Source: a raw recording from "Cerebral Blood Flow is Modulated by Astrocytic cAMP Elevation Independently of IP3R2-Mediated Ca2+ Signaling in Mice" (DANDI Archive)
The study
The authors ask whether raising cAMP in mouse cortical astrocytes affects vessel diameter, and whether calcium release through IP3R2 is needed. Astrocytes express bPAC, a bacterial enzyme that makes cAMP under blue light, delivered by AAV. Control mice and IP3R2 knockouts serve as comparisons.

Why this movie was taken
It is one of many recordings of bPAC and control mice given a 1 s blue-light pulse; it was not chosen for what it shows. Awake male, 12 weeks, somatosensory cortex from above, one-photon macroscope. The file lists strain B6.129S4-Itpr2^(tm1Kmik), but the caption does not call it a knockout, so IP3R2 genotype is unsure. Albumin-mScarlet labels plasma; neither cAMP nor calcium is shown. Left: fluorescence. Right: smoothed change from the first 14 s, black -5% to white +5%. Bright lines along both walls mean widening, dark lines narrowing, one of each movement. Blue light: 14.2-15.2 s; its leak can dim all vessels. Bleaching background can slowly brighten all vessels. Excerpt, 0-89.4 s, 0.6 s per frame (3 raw frames averaged); sideways shifts corrected, broad brightness changes divided out. Scale not recorded.

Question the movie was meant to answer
Does the diameter of any surface vessel change after the blue-light pulse, and if so which, in what direction and when?

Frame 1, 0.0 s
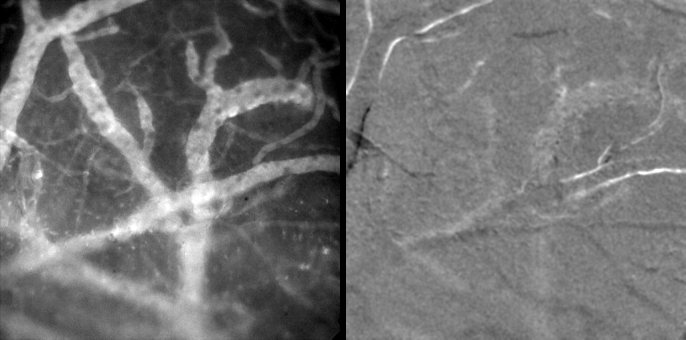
This is the surface of the somatosensory cortex in an awake mouse, where pial arteries bring blood in and pial veins collect it. Arterial smooth muscle sets vessel diameter, while thinner-walled veins mostly follow pressure and flow. Astrocytes, invisible here, form the glia limitans beneath these vessels and wrap penetrating arterioles and capillaries with endfeet. The experiment will use blue light to make astrocytic bPAC produce cAMP, and asks whether that signal, with or without calcium release through IP3R2, reaches the vessel wall.

Albumin-mScarlet fills the plasma of every vessel. The looping and diagonal vessels, with uneven outlines, are probably veins. The smoother left trunk and the right-hand branch, which runs across the looping vein, could be arteries, and the slender vessel curving down to that branch is a candidate arteriole, but labelled plasma alone cannot identify them. Dark spots inside the wide vessels may be cells or wall structures excluding plasma.

No light has been given, yet the vessels are not at their 14 s average. The right-hand branch, with bright lines along part of both walls, is about 10% wider, the slender vessel several percent and the upper left trunk about 3%. A dark line along the trunk's inner wall farther down reflects tissue displacement. Spontaneous vasomotion or changing arousal could explain this moving baseline, against which any response must be judged.

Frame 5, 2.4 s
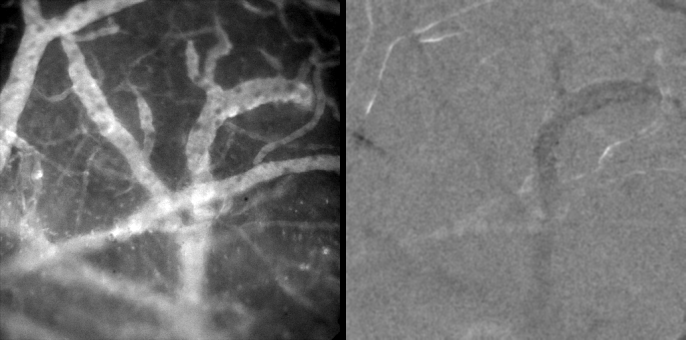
Before any light, the probable arteries are settling toward their average calibre. The right-hand branch loses about half its extra width by 0.6 s and nearly all of it by 1.2 s, leaving only faint wall traces at 2.4 s, while the upper left trunk settles more slowly. The slender candidate arteriole, also a little wide at first, is near its average by 1.2 s. Smooth muscle regaining tone, or a passive wall relaxing after a pressure change, would fit, perhaps after movement or arousal before recording began.

At 1.2 s mostly one wall of the arteriole turns dark, then bright by 2.4 s. A single edge reversing within about a second suggests the vessel was nudged sideways, rather than its smooth muscle constricting and dilating.

The looping vein dims across its whole lumen by 2.4 s, as does its apparent continuation beyond the crossing, without paired dark walls. The diagonal vein dimmed similarly but briefly around 0.6 s. Because single veins are affected, this is probably more red cells displacing labelled plasma, though a small focus change is possible; it is not evidence of narrowing.

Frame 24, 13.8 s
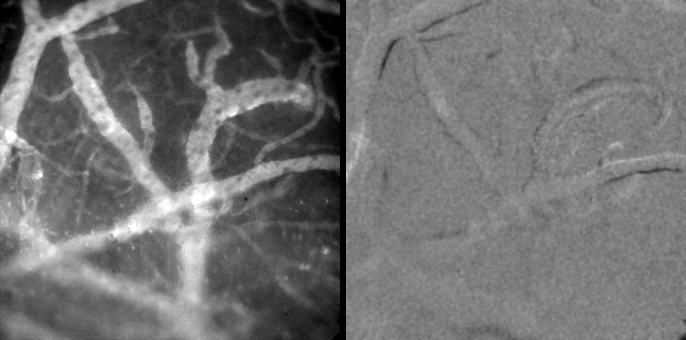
The cortex is still unstimulated, and its vessels go on drifting around their resting calibre. By 6.0 s nearly all of them match the baseline average. At 8.4 s dark segments appear on the right-hand branch, on opposite walls along different stretches, and on the slender candidate arteriole, a hint of slight, brief narrowing. Spontaneous vasomotion or an arousal change could do this, but neither is shown.

From 12.0 s the tissue itself seems to move. The right-hand branch gains one bright and one dark wall, strengthening by 13.8 s, while the looping vein darkens along its outer edge and the left trunk along its inner edge, with its outer side brightening lower down. These mismatched walls mean displacement, probably from local brain motion left after correction, rather than smooth-muscle activity.

The looping vein's lumen went from dim to bright by 10.2 s and then faded, with the diagonal vein brightening alongside. This reversal fits a shifting red cell-to-plasma ratio, though the shared timing makes a focus change harder to dismiss. Any light response must exceed these movements.

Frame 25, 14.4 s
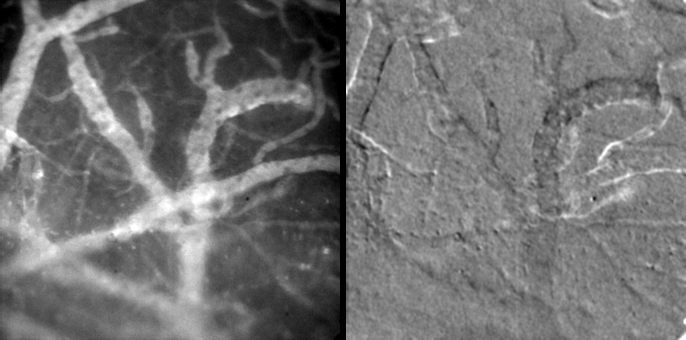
The blue pulse is on, so astrocytic bPAC should be starting to make cAMP, and the probable arteries are already beginning to widen while the tissue jolts. The slender candidate arteriole gains bright lines along both walls over its middle stretch and is about 6% wider. The right-hand branch's lower wall turns from dark to bright while its upper wall holds its place, which adds about 5% to its width; the left trunk is not yet wider. In other work, light-driven astrocytes raised cortical blood flow after about 0.7 s (PMC4468581), so speed alone does not exclude a relay, but arousal, or light acting on smooth muscle directly, could be as quick.

Movement is mixed in. The looping vein turns bright along its inner wall and dark along its outer wall, the left trunk brightens on its outer side and darkens on its inner side, and small specks across the field gain paired light and dark edges. The animal may have shifted or startled at the light, but behaviour is not shown.

The looping vein's lumen dims patchily, along with other wide vessels. Blue-light leak is the likely cause, with focus or passing red cells also possible; narrowing is not shown.

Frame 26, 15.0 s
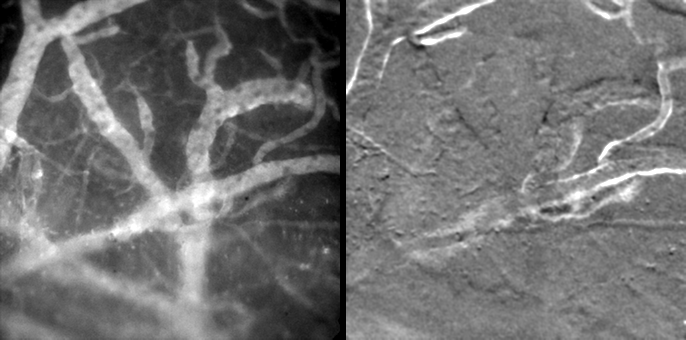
The probable arteries are now widening clearly, as the blue pulse ends. The slender candidate arteriole has bright lines along both walls for most of its length and is about 15% wider; the right-hand branch has gained about as much, mainly at its lower wall with a thinner line along its upper wall. The vessel joining the left trunk from above is about 9% wider and the trunk about 4%. The looping and diagonal veins change by under 3%, in no common direction. The cortex is still displaced, since the looping vein's upper arch and small specks keep their opposed edges, but displacement cannot make both walls of several vessels bright.

This selectivity suggests arterial smooth muscle relaxing, so the right-hand branch and left trunk behave as arteries.

An onset within a second of light is early for cAMP acting through a relay, though not impossibly so. A startle or arousal response could do it, and blue light alone dilates arterioles in mice without any opsin while sparing veins (PMC5290324). In two control mice of this dataset, arteries also widen briefly just after the same pulse, so astrocytic bPAC is not needed for a response of this kind.

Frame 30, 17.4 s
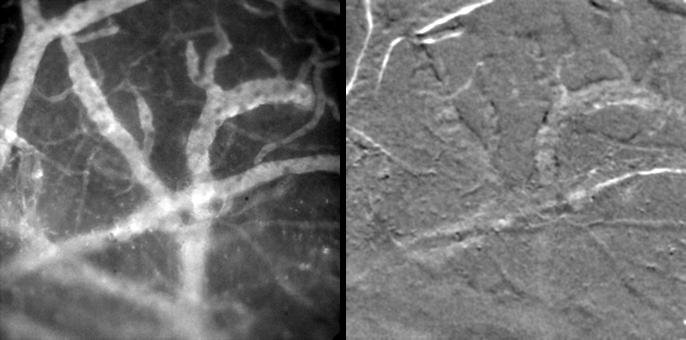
The probable arteries reach their greatest width just after the pulse and then begin to recover, the slender arteriole first. The right-hand branch peaks at about 20% above its average at 15.6–16.2 s, the vessel joining the left trunk at about 14%, and the trunk itself at 6–9% by 16.2 s. The slender candidate arteriole peaks at 15–20% at 15.6 s, loses most of this by 16.8 s and is close to resting calibre at 17.4 s. The branch is then still about 10% wide and the trunk about 5%.

Smooth muscle is probably regaining tone, sooner in the small vessel than in the large ones, although falling pressure could contribute. In neurons, the cAMP made by bPAC after a brief flash peaked within about a second and took some 10 s to fall by half (PMC8522238), so cAMP alone does not easily explain so quick a reversal; arousal or direct light effects remain possible.

The branch's lower line outlasts its upper one because the vessel is also shifted. The looping vein's lumen brightens by 17.4 s beside a bright inner wall, while fine outlines stand out across the field, so movement or a focus change explains it better than extra plasma.

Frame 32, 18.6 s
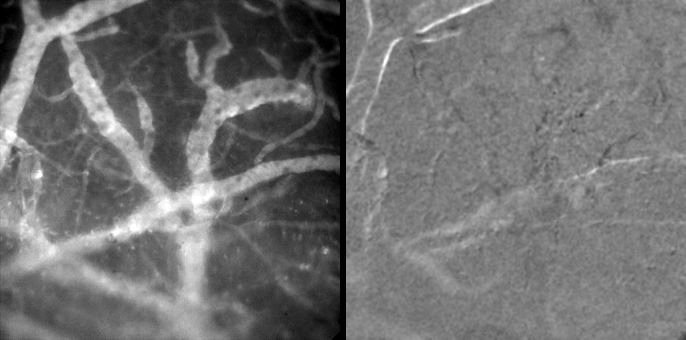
The widening is now uneven: the left trunk still holds extra width while the right-hand branch is nearly back to rest. Near its top the left trunk, about 4% wide, keeps a bright line on each side, the outer one weakening and the inner one reaching farther down by 18.6 s; the vessel joining it from above holds about 5%. The right-hand branch has thin lines on both walls at 18.0 s, when it is still about 5% wide, but mainly the upper line remains at 18.6 s, a residual of about 3%. Slow recoil after a pressure rise, or lasting smooth-muscle relaxation, could explain the trunk.

The slender candidate arteriole shows a dark segment toward its lower end and faint dark marks higher up. This could be a slight constriction past baseline as tone returns, but the change is no larger than its resting fluctuation and displacement is not excluded.

The looping vein's brightening fades along with the fine outlines across the field, which supports a brief movement or focus change rather than plasma arriving after the dilation.

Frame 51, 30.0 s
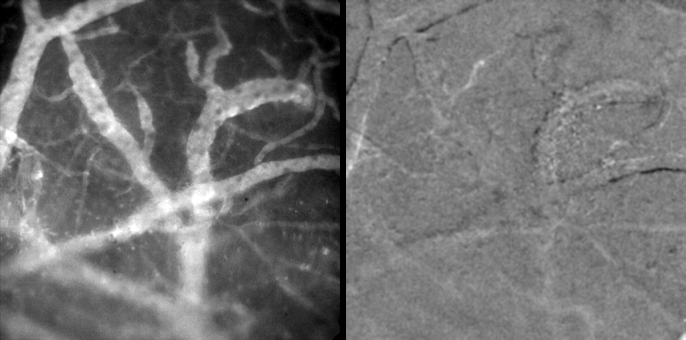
The larger probable arteries lose their remaining extra width and the cortex settles slightly displaced. The left trunk is still about 3% wide at 20.4 s and close to its average by about 23 s; afterwards its darkening outer wall against a brighter inner wall is mostly displacement. Recovery over several seconds fits passive recoil, though slow return of smooth-muscle tone remains possible. The right-hand branch acquires a dark lower wall against a faintly bright upper one, mainly a shift, with at most 2–4% narrowing toward the field's edge. The slender candidate arteriole shows no lasting constriction.

A fine, winding vessel beside the diagonal vein brightens again from 20.4 s, is brightest near 22 s and stays bright to 30.0 s. It had already brightened with the arteries at 15–18 s, faded by 19 s, and was bright at 0.0–1.2 s before any light. Its plasma volume has probably risen through slight dilation or fewer red cells inside; its walls are too close to separate these. Its timing could fit a slow astrocytic signal, but the same brightening before the pulse makes spontaneous capillary flow changes as likely.

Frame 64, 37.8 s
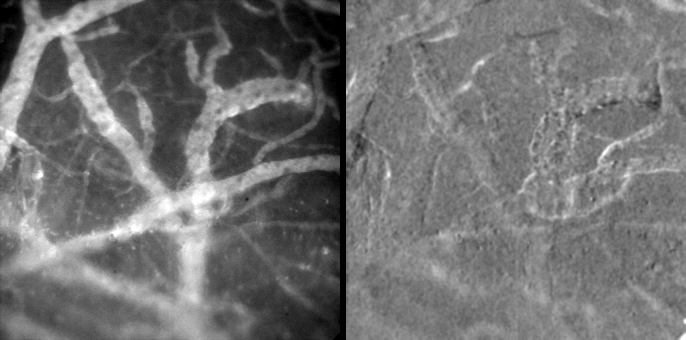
The right-hand branch and the slender candidate arteriole probably widen slightly twice without another light pulse, returning close to resting calibre in between. At 31.2 s the arteriole is about 7% wide, brightening mainly along one edge, and the branch and left trunk about 1–3%. All are nearly flat at 35.4 s. The arteriole widens again from 36.6 s, and by 37.8 s the branch is about 2–4% wide with a thin line along its lower wall, while the small vessel beneath the crossing is brightly outlined. Episodes about 5 s apart suit smooth-muscle vasomotion or repeated arousal better than one sustained astrocytic cAMP signal, although cAMP could modulate such rhythms.

Movement contributes: the left trunk's inner wall goes from bright to dark by 37.8 s, and the diagonal vein brightens mostly along one wall, so neither shows clear widening at that point.

The fine winding vessel dims markedly by 35.4 s and is bright again by 37.8 s, so its change is a fluctuation and not a lasting switch. Plasma content, slight calibre changes or focus could explain it.

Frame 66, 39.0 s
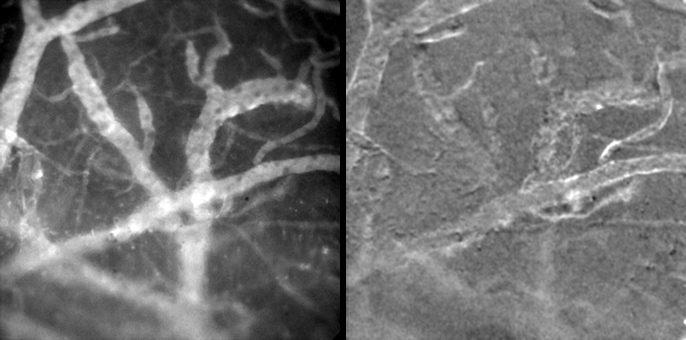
The right-hand branch is now clearly widening, and the change involves several probable arteries at once. By 38.4 s it has continuous bright lines along both walls from the crossing to the field's edge, about 8–11% of extra width, and it holds this at 39.0 s, with the lines extending more faintly beyond the crossing. The slender candidate arteriole is bright along both walls over much of its length; it peaks near 17% along its lower stretch at 38.4 s and has lost half of that by 39.0 s. The upper left trunk brightens on both sides, about 3% wide, so its earlier dark inner wall has reversed.

The looping vein's inner wall flips from dark to bright by 39.0 s without a clear matching outer line, so movement dominates there; the diagonal vein shows no clear widening. This selectivity probably reflects smooth muscle relaxing together across connected arteries, though a pressure rise could contribute. About 24 s after light, slower astrocytic cAMP signalling could take part, but the resemblance to the 15.0 s episode, at roughly half its size in the branch, keeps arousal or vasomotion equally plausible.

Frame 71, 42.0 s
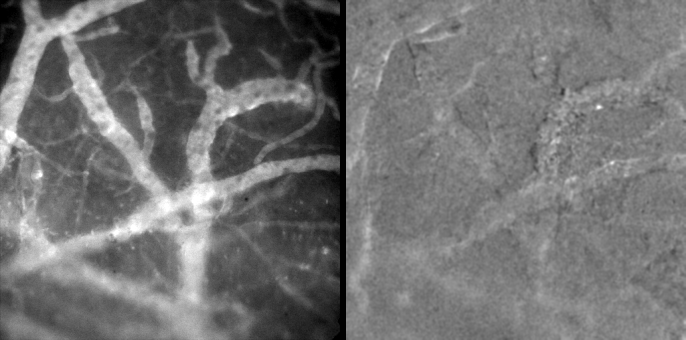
The widening of the right-hand branch and slender candidate arteriole subsides over about 3 s, unevenly. The branch drops to about 6% toward the field's edge by 39.6 s and holds there to 40.8 s, with lines on both walls at first, mainly the lower at 40.2 s, then thin ones on both sides again. By 42.0 s only a weak upper line is clear and the branch is close to resting calibre. The arteriole fades by 40.2 s, brightens slightly at 40.8 s and is nearly flat by 42.0 s. Smooth muscle has probably regained tone after vasomotion or arousal, giving no support for one sustained cAMP-driven dilation. The small rebound within 0.6 s is fast for muscle, so movement, focus or pressure pulses probably contribute to it.

The left trunk keeps a bright inner wall without a matching outer one, which suggests displacement with at most 2–3% of remaining width. The looping vein's lumen brightens around 40.2 s and fades in a grainy pattern, consistent with changing red cell content, but its dark outer edge at 42.0 s is unpaired and does not show narrowing.

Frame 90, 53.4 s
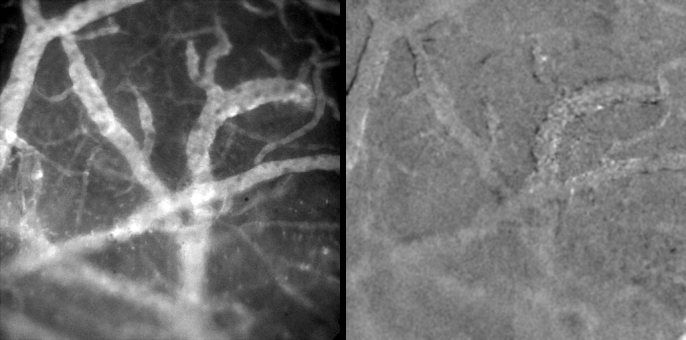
No artery shows a clear, lasting diameter change here; the cortex mainly shifts once and then settles slightly off its baseline position. At 43.8 s the right-hand branch gains a bright upper wall and a dark lower one, while the left trunk's inner wall brightens sharply and the candidate arteriole brightens unevenly beside a dark edge. The branch gains only about 1% and the trunk about 2%, and most of this fades by 45.6 s, so a brief body or brain movement fits better than smooth muscle relaxing.

From 48.0 s the branch keeps a dark lower wall and the left trunk a dark outer wall against a brighter inner one, again mostly displacement. The fine winding vessel fades to its starting brightness by about 52 s. The looping vein's outer wall darkens, most strongly at 51.6 s, and part of its inner wall near the far end is also dark. This amounts to about 1%, so slight narrowing and a small shift are both possible. Its brighter lumen is not a venous sign, because the arteries brighten by as much, as expected from slow bleaching of the background. About 35 s after light, nothing here requires a sustained astrocytic cAMP effect on vessel tone.

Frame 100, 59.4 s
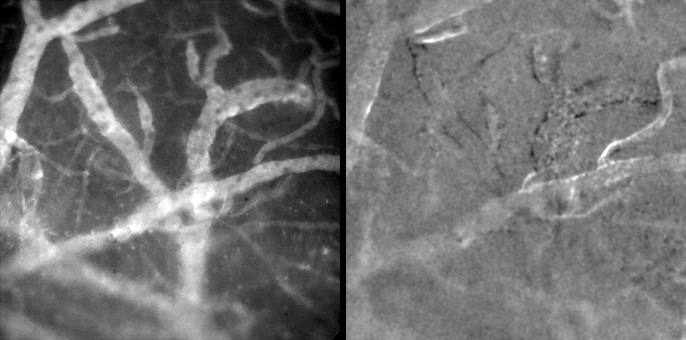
The probable arterial network widens twice, about 45 s after the light pulse. By 56.4 s the slender candidate arteriole is bright on both walls, about 9% wide along its lower stretch, and bright lines also appear on the right-hand branch, a stub near the crossing, the small vessel beneath it and a side branch off the left trunk. The arteriole is nearly flat at 58.2 s, then widens by about 13% at 59.4 s. The branch gains only 3–4% each time. The same vessels respond twice while the diagonal vein does not, so real calibre change outweighs displacement, though the branch's lower wall is weak at 59.4 s. Smooth muscle relaxing with arousal or movement, plus pressure pulses, could do this; episodes 3 s apart do not look like one sustained cAMP-driven dilation.

The looping vein has dark segments along both walls by 59.4 s, and it and the diagonal vein are now about 1–3% narrower than at the start. Slight narrowing is possible, perhaps from mild compression or pressure change, but in the looping vein the outer wall has moved most, so a slow local shift is not excluded.

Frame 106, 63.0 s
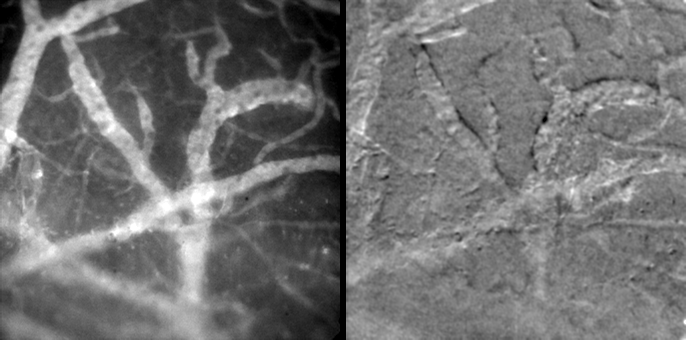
The probable arteries regain their tone within about a second, then begin to widen again as the tissue jolts. The slender candidate arteriole falls from about 13% to 3% of extra width by 60.6 s, and the small vessel beneath the crossing and the left trunk's side branch lose their paired bright walls with it. So quick a return suits transient relaxation or a pressure pulse better than lasting cAMP-driven dilation. The right-hand branch then gains a bright upper and dark lower wall by 62.4 s, mostly a shift.

The looping vein keeps dark segments along both walls through 62.4 s, after the arteries recover, so slight narrowing of about 2–3% remains possible. Its lumen is no brighter than those of the arteries, so that brightness says little.

At 63.0 s the tissue moves abruptly: the looping vein's inner wall flips to bright while its outer wall darkens further, and small structures across the field gain light and dark edges. In the same 0.6 s the side branch gains bright edges and the right-hand branch widens by about 2–4%, so dilation is starting too. This resembles 14.4 s but comes without light, so such events do not require the pulse.

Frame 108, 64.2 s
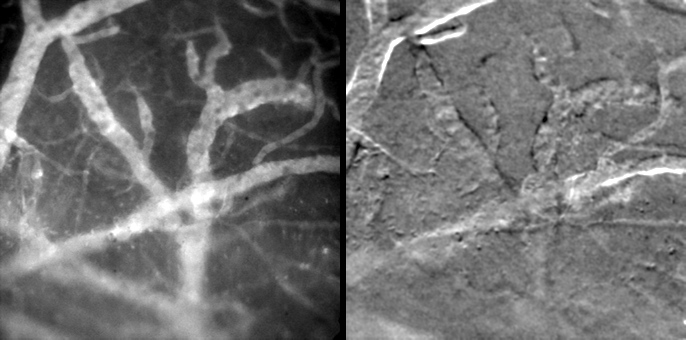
The probable arterial network is widening again, about 49 s after the light, and the dilation builds over the 1.2 s that follow the jolt at 63.0 s. The left trunk gains bright lines on both walls by 63.6 s, stronger at 64.2 s when it is about 4–6% wide, continuous with the vessel joining it above, about 8% wide, and with its side branch. The slender candidate arteriole widens along its length. The right-hand branch is 8–9% wide; its strong line lies on the lower wall, with a partly dark upper wall, so some shift is mixed in.

The looping vein still carries opposed edges along its upper arch, so the tissue remains displaced. The diagonal vein keeps dark walls and is about 3–5% narrower than at the start, slightly more than before the jolt, perhaps squeezed while the arteries fill, though displacement could contribute. This selectivity again marks the left trunk as a probable artery whose smooth muscle relaxes. Movement with widening repeats the 14.4–15.0 s sequence without light, at about half the size in the branch, favouring arousal or locomotion over astrocytic cAMP, though behaviour is not shown.

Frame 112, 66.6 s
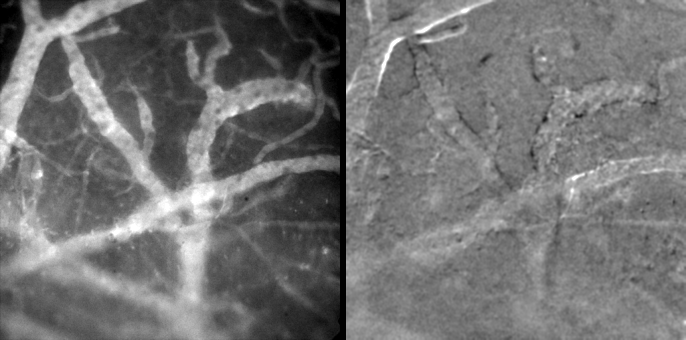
The slender candidate arteriole recovers first and the larger probable arteries more slowly. Its bright walls peak at 64.8 s, fall sharply by 65.4 s and leave only a faint trace at 66.6 s. The right-hand branch, the vessel above the left trunk and the trunk itself also peak at 64.8 s, at about 12, 9 and 4–7%, and at 66.6 s still hold about 5, 5 and 3–4%. The left trunk and its side branch keep bright edges, thinning steadily. As the shift of the right-hand branch subsides, thin lines on both its walls remain at 66.6 s, showing that its widening was real.

Smooth muscle is probably regaining tone as a movement- or arousal-linked dilation ends, sooner in the small vessel, as after the light pulse; falling pressure could contribute. This brief course argues against a sustained cAMP-driven dilation.

The looping vein's inner wall turns dark again by 65.4 s, joining dark segments outside, and the vein is about 2% narrower than at the start. Slight narrowing or a small local shift could explain this, and they remain inseparable.

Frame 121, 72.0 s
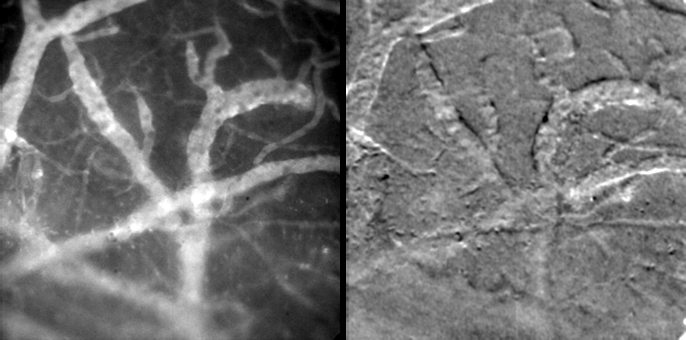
The probable arteries regain tone, then widen again modestly as the tissue moves. The right-hand branch's paired lines are nearly gone by 67.8 s, and the left trunk and its side branch fade to about 2% of extra width, so the widening after the 63.0 s jolt lasts only a few seconds. The slender candidate arteriole has a dark edge along its lower stretch at 67.2 s that is gone by 68.4 s; its width is at baseline, so a small shift is likelier than constriction.

At 70.8 s the right-hand branch is 5–7% wide, the vessel joining the left trunk about 6% and the trunk about 4%, and the slender arteriole brightens too, a third network-wide dilation within some 15 s. Movement accompanies it: strongly by 72.0 s the looping vein is bright along its inner wall and dark along its outer wall, the branch brightens mainly along its lower wall, and fine vessels gain opposed edges. Arousal or locomotion moving the animal and relaxing arterial smooth muscle would fit.

The looping vein's paired dark walls are hidden by this displacement, so its possible slight narrowing cannot be followed at that moment. About 57 s after light, no sustained cAMP-driven diameter change is evident.

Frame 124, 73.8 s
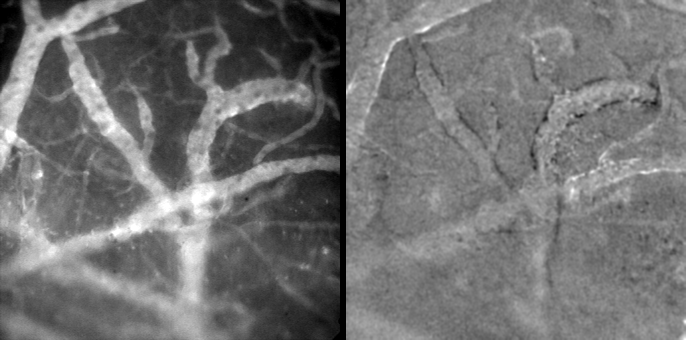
As the tissue movement subsides, the probable arteries still hold the modest extra width they gained around 70.8 s. The right-hand branch keeps its bright lower wall and regains a patchy upper line near the crossing by 73.8 s, about 4–5% wide. The vessel joining the left trunk and the trunk itself hold about 3%, although the trunk is bright mainly on its inner wall. The slender candidate arteriole brightens at 72.6 s, weakens, then brightens faintly again. This slower decline than after the light pulse suggests smooth muscle only gradually regaining tone, or repeated small arousals.

The looping vein's bright inner wall fades and turns dark by 73.8 s, while its outer wall and far end stay dark, so the slight narrowing hidden by displacement is again visible. The diagonal vein also keeps partial dark edges on both sides. Both veins are about 2–4% narrower than at the start, and by no more than before this arterial dilation, so arteries squeezing veins within the rigid skull would not explain it by itself. Such fluctuations about 59 s after light do not point specifically to astrocytic cAMP.

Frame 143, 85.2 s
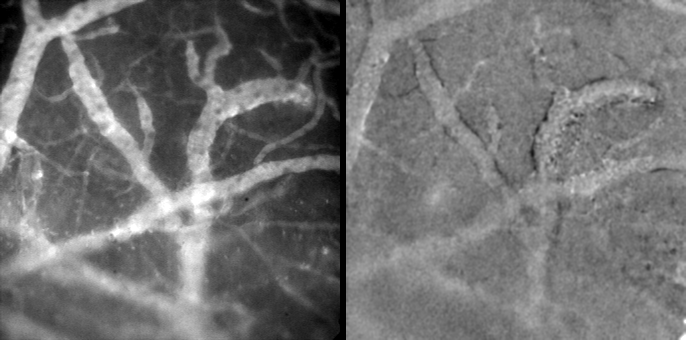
The probable arteries give up the last modest widening, while the veins stay in their altered state. The right-hand branch falls from about 7% toward the field's edge at 74.4 s to 1% by 76.2 s, and the left trunk returns close to its average over the same seconds. By 85.2 s the branch's lower wall is dark toward the field's edge, a slight shift. The slender candidate arteriole has a short dark edge along its lower stretch at 79.2 and 81.6 s, but its width stays at or slightly above average, so displacement explains this better than smooth muscle overshooting. The left trunk's bright inner wall shrinks to a short segment, with no clear widening.

The looping vein keeps dark edges on both walls throughout, and the diagonal vein partly so, both about 2–3% narrower than at the start. This persistence after arterial recovery argues against arteries compressing them. Slight sustained venous narrowing, perhaps from lower venous pressure, is possible, but so is slow local displacement. Their bright lumens do not help, because the arteries have brightened at least as much, as background bleaching would produce. A venous link to the light pulse 70 s earlier remains unproven.

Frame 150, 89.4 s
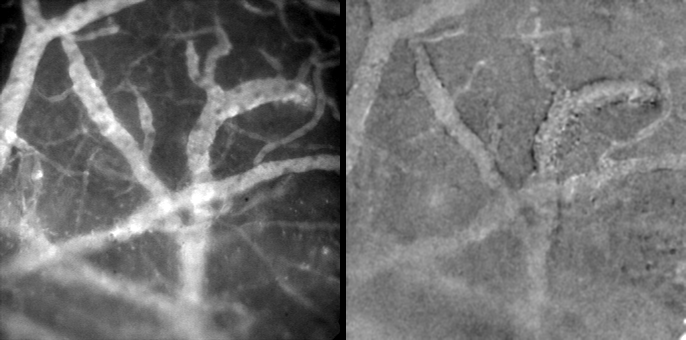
The slender candidate arteriole is probably slightly wide as the record ends, about 74 s after the light. It brightens along its lower stretch at 86.4 s, farther along its curve by 87.6 s, and, after a slight fading at 88.8 s, has thin bright lines on both sides of part of its length at 89.4 s. This amounts to about 4–6% along its lower stretch, little more than its resting fluctuation. The left trunk's side branch also brightens, but the trunk shows no paired lines. The right-hand branch loses most of its dark lower wall without widening, so some displacement is relaxing too. Renewed vasomotion or arousal would fit.

The looping vein keeps its dark walls, leaving slight narrowing and local displacement unresolved.

Overall, probable arteries widen within a second of light, most strongly just after the pulse, and recover over seconds, but smaller episodes of the same kind recur without it. This single recording therefore shows no sustained dilation and cannot assign the first response to astrocytic cAMP, or test IP3R2. Two control mice of this dataset also dilate briefly after the pulse, so repeated trials against controls are needed.

